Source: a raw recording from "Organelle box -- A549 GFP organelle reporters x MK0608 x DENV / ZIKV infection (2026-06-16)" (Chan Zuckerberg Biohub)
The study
Live A549 human lung adenocarcinoma cells, each well carrying one GFP organelle marker and one mCherry virus reporter, are filmed uninfected or infected with dengue or Zika virus, with MK-0608 (an inhibitor of viral genome replication) or its solvent DMSO.

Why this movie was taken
It is one of 16 fields from well C4, Zika virus plus DMSO, in a collection comparing infection and drug arms; it was not chosen for what it shows. Top left: GFP-SEC61B (endoplasmic reticulum), maximum projection that may not span the cells' whole depth. Top right: label-free phase, one plane. Bottom left: mCherry pAL17, a Zika translocation sensor; from general knowledge, not the record, such sensors are anchored in the endoplasmic reticulum and designed to enter the nucleus once cut by viral protease. Bottom right: merge, GFP green, mCherry magenta. Four frames, at 0, 6, 12 and 18 h after the first; filming began a few hours after virus was added, dose not given. 0.353 µm per pixel. Fluorescence is shown at gamma 0.7 with fixed contrast, and the brightest parts can saturate; there is no bleaching, drift or focus correction. Cells can move, divide or detach unseen between frames.

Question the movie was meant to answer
Do the distribution of the Zika sensor and the appearance of the endoplasmic reticulum change over 18 h in infected, vehicle-treated cells, and if so in which cells and when?

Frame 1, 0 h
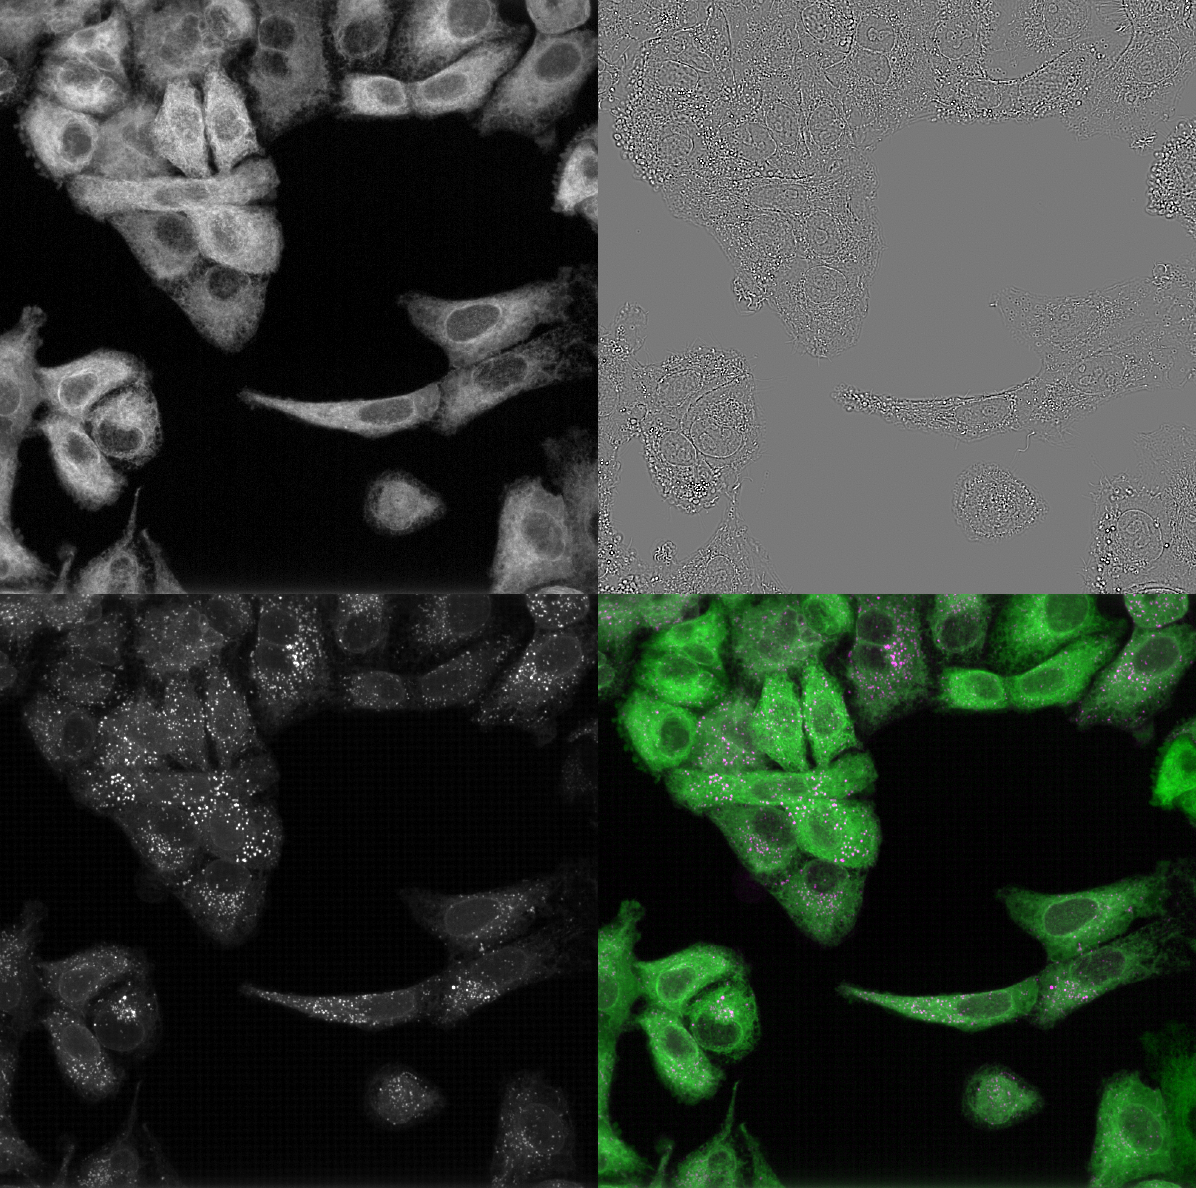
These A549 cells, a lung epithelial line, grow as adherent islands and short chains with open substrate between them. GFP-SEC61B, a subunit of the ER protein-conducting channel, marks the membrane that Zika virus uses: in other work, flaviviruses translate their polyprotein there, and the viral NS2B-NS3 protease cuts it on the cytosolic face while replication remodels the membrane into vesicle packets. The sensor should exploit that protease: while intact it stays tethered to the ER, and once cut its mCherry part should enter the nucleus. DMSO leaves replication unblocked, so the test is whether, and in which cells, nuclear mCherry appears and the ER reorganizes.

For now the cells show no clear sign of either. The ER rings each nucleus as a nuclear envelope and spreads through the cytoplasm, thinning to a lacy network at flat edges, without an obvious condensed mass beside the nucleus. The sensor is faint and diffuse, no nucleus stands out above its cytoplasm, and many cells carry bright cytoplasmic puncta that SEC61B does not mirror. These are probably mCherry accumulated in lysosomes, where it resists degradation, though aggregates are possible. SEC61B and sensor levels differ between neighbours, probably from uneven expression. A few hours after virus addition, this fits uninfected cells or infection too early for detectable cleavage.

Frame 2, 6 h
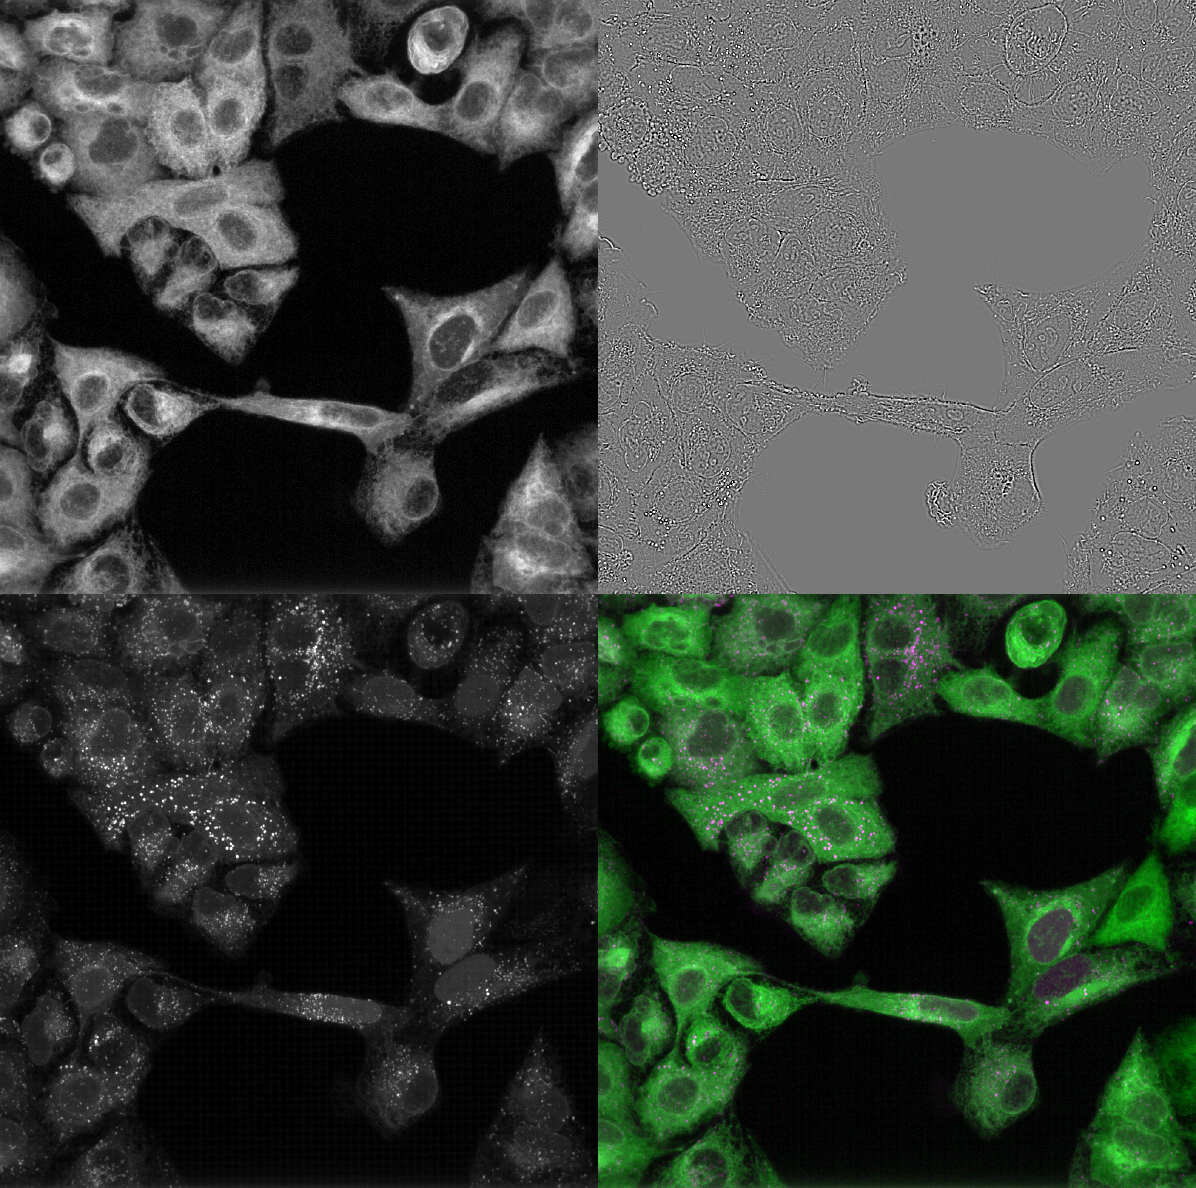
Zika protease has probably become active in a few cells. In the chain crossing the open substrate, two neighbouring cells now hold diffuse mCherry in their nuclei above the surrounding cytoplasm. At 0 h these nuclei did not stand out, so this fits sensor cut free from the ER and imported. The elongated cell beside them shows a weaker nuclear rise, and two cells bordering the large gap are fainter candidates. A comparable dengue reporter began to enter nuclei about 8 h after infection (PMC9640912), so a start in this window is plausible.

The ER is changing in more cells than the sensor is. SEC61B now forms a bright patch or crescent against the nucleus in these three chain cells, but also in the small cells at the island's tip and in several cells of the cluster at the chain's left, whose nuclei remain dark or close to cytoplasm level. Viral remodelling may therefore gather ER before cleaved sensor is detectable. Modest patches of this kind also occur in uninfected cells of the same study, where a nucleus is notched or the cell is thick, so alone they do not prove infection. Most cells still lack a clear nuclear signal, so infection is either uneven or not synchronous.

Growth continues meanwhile. Small cells have replaced larger ones at the island's tip, probably through unseen divisions, and the isolated cell has apparently joined the chain.

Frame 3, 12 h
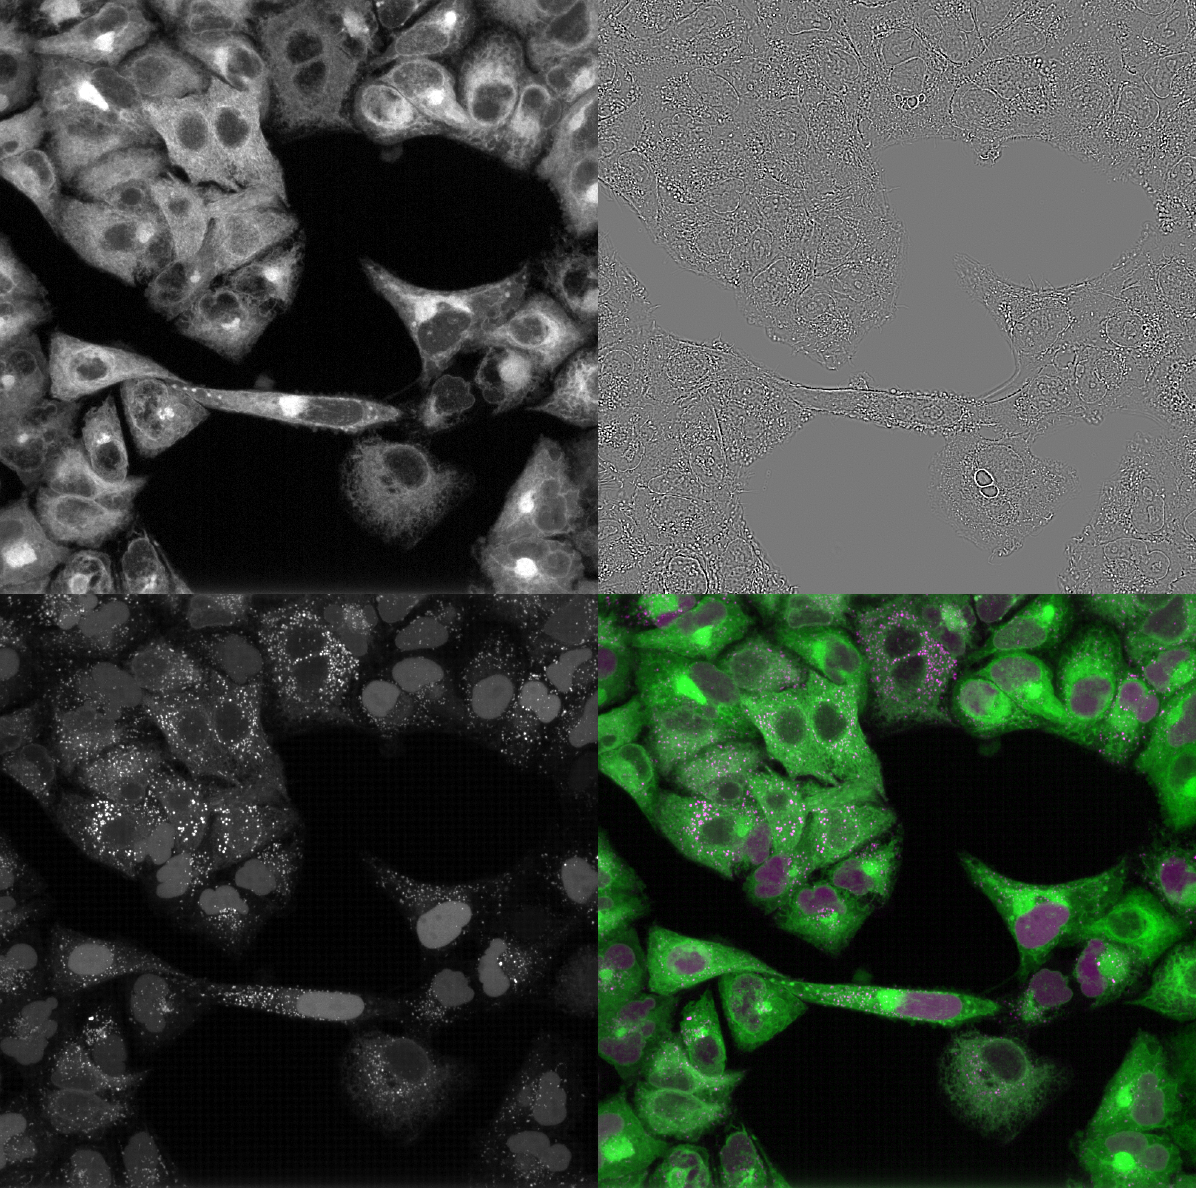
Infection has become widespread: viral protease is now probably active in most cells outside the upper island's centre. Diffuse mCherry fills nuclei along the chain, at the island's tip and in many surrounding cells, including nuclei that were dark at 6 h; the count of clearly enriched nuclei rises from about 4 to about 27.

The ER has reorganized in many of the same cells. SEC61B is concentrated in a compact mass beside the nucleus, often in a notch, probably where replication-driven remodelling gathers membrane; in other work Zika concentrates ER into perinuclear replication compartments rich in viral proteins and double-stranded RNA (PMC10754076). In the elongated chain cell, a modest patch with weak nuclear mCherry has become a dense mass beside a bright nucleus. The cell at the chain's left end has a positive nucleus without such a mass, suggesting that cleavage can be detectable before full condensation.

Several central island cells, including a closely apposed pair with no visible boundary between them, keep dark nuclei and spread ER, as do the upper binucleate cell and the lone cell below the chain, so they are uninfected or lagging. Two smaller positive cells replace one positive chain cell, probably through division.

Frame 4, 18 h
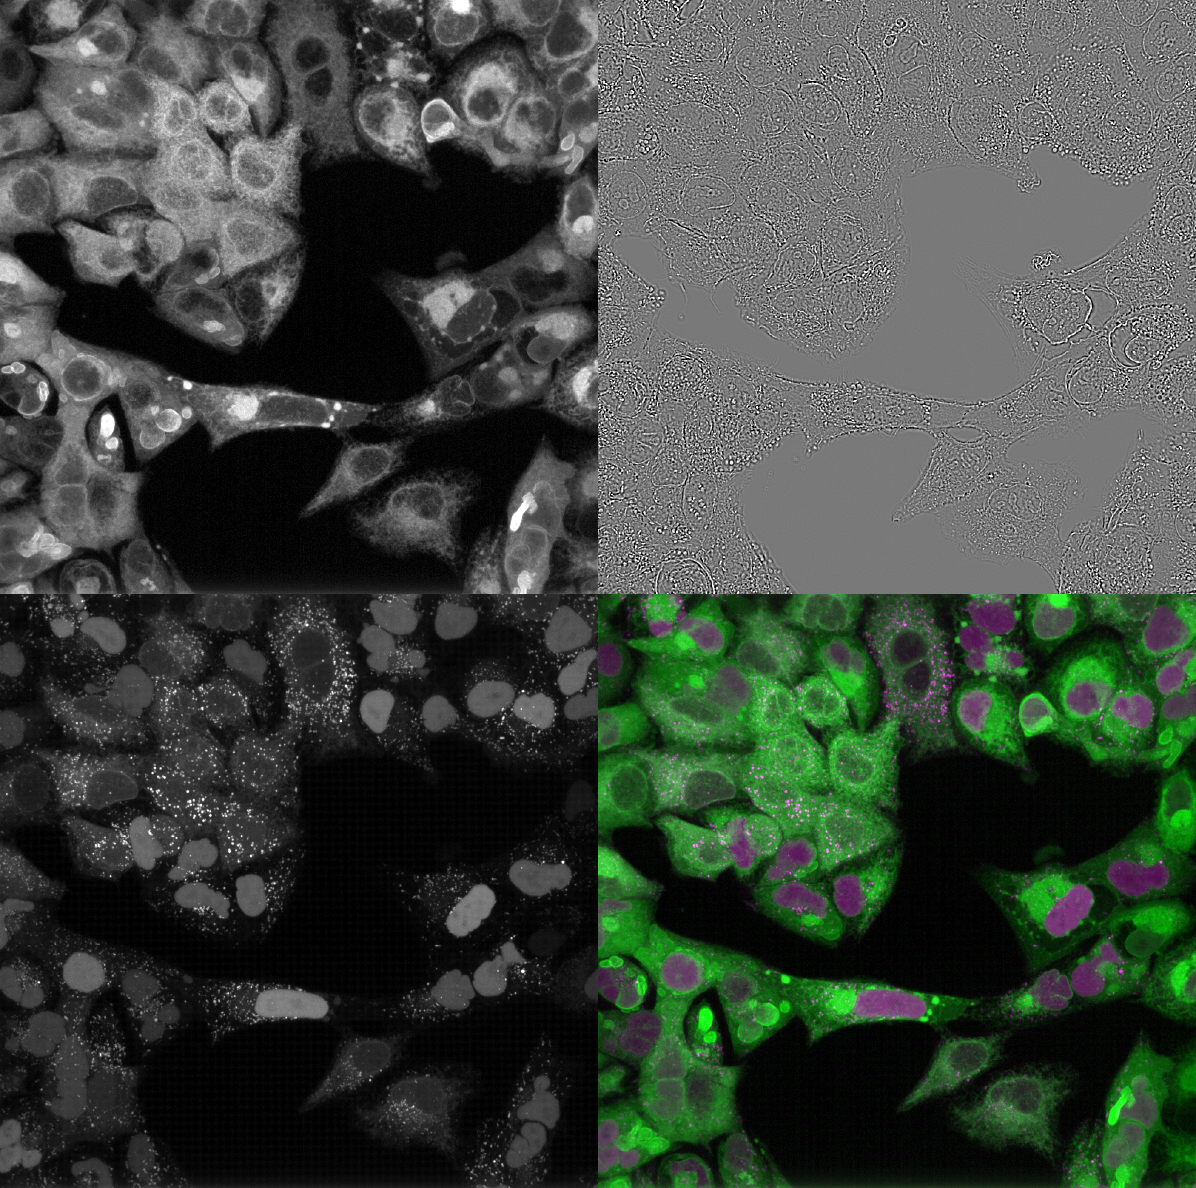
Infection has progressed more in depth than in spread: enriched nuclei rise only from about 27 to 31, while their typical sensor level climbs by roughly a quarter. The spread has not stopped, because cells just below the chain's left end, dark-nucleated at 12 h, now hold nuclear sensor with their ER still spread.

The ER of many positive cells is becoming severely distorted. In the large cell at the gap's edge, the SEC61B patch has roughly doubled into a broad, lobed mass of about 140 square micrometres beside the nucleus, while the elongated chain cell keeps its dense mass and gains bright ER globules. Elsewhere compact masses have given way: one in the upper left of the island has dwindled to a small globule beside a still-positive nucleus, and cells around the chain's left contain SEC61B-rich rods or stacked rings. The sensor-poor rods and rings are probably collapsed or whorled membrane, from viral remodelling, ER stress or marker overexpression. Two large SEC61B-rimmed balls near the chain's left end are different, because they hold sensor at nuclear level and are probably nuclear lobes or pieces. Near the upper edge, one cell has several separate sensor-filled nuclear lobes among ER globules, and a small rounded cell has a tight ER shell. These suggest injury, but death is not established.

The chain's left-end cell remains positive without a compact mass, so condensation does not promptly follow cleavage in every cell.

Central island cells and the upper binucleate cell still lack nuclear enrichment. Smaller sensor-negative cells replace the island's close-set pair, and two replace the lone cell, probably through division, suggesting that uninfected or lagging cells keep proliferating.

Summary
Zika virus builds its proteins and replication sites on the ER, so a protease sensor and an ER marker report two sides of one infection. At 0 h, SEC61B forms nuclear envelopes and spread networks, and no nucleus is clearly enriched in sensor. By 6 h, two chain neighbours hold nuclear mCherry and a few cells a weaker rise, probably sensor cut by NS2B-NS3 and imported; ER patches lie beside these nuclei and beside several nuclei still dark. By 12 h, about 27 nuclei are enriched, mostly outside the upper island's centre, and many positive cells have a compact juxtanuclear ER mass, probably membrane gathered by replication. By 18 h, nuclear sensor is brighter but only slightly more widespread, and the ER is more distorted: one mass is broad and lobed, another has dwindled, and other cells hold globules, rings or rods. A small rounded cell and one with a multi-lobed nucleus among ER globules suggest injury, but death is not established. Central island cells remain sensor-negative with mostly spread ER, and smaller cells replacing larger ones suggest continued division.

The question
Yes, both change. Sensor distribution shifts from cytoplasmic at 0 h to nuclear in a few cells at 6 h and most cells outside the island's centre at 12 h, persisting at 18 h. ER patches appear from 6 h, become compact masses at 12 h and distort by 18 h, mainly in sensor-positive cells. Central island cells and the upper binucleate cell lack nuclear enrichment throughout. Six-hour gaps blur onset, order and cell identity. Two uninfected vehicle fields show essentially no nuclear sensor and no comparable increase in ER masses over 18 h, while a second field of this well repeats both changes, which supports Zika as the cause; modest ER patches do occur without virus. In two MK-0608 fields few nuclei are enriched at 12 h but many by 18 h, with smaller ER changes. That suggests delay rather than complete block, from one well only.

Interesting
1. Sensor-negative cells cluster in the island's centre. Crowding may limit virus access, but the sparse cells below the chain are also negative, and another field of this well has positive cells within a packed island. Related cells may share resistance; their mostly spread ER argues against a merely silent sensor. Staining for viral envelope or double-stranded RNA, with density mapped across fields, would separate missed infection from missed reporting.

2. Sensor import and ER gathering can separate in both directions. The chain's left-end cell stays positive at 12 and 18 h without a compact mass, whereas tip and left-cluster cells have ER patches at 6 h beside dark nuclei and positive nuclei at 12 h. Viral load or sensor level could explain this. Confidence is moderate for the first, low for the second, because uninfected cells can show modest patches. Imaging every 15 minutes, then viral RNA staining, would test it.

3. Many positive nuclei are indented or lobed, some beside ER masses. Lobed and multiple nuclei are also common in the uninfected fields, so the shape itself is not a sign of infection, and ER may simply fill existing notches; a growing mass could still deepen them. Three-dimensional imaging with lamin and microtubule markers, following the same cells before and after infection, would help.

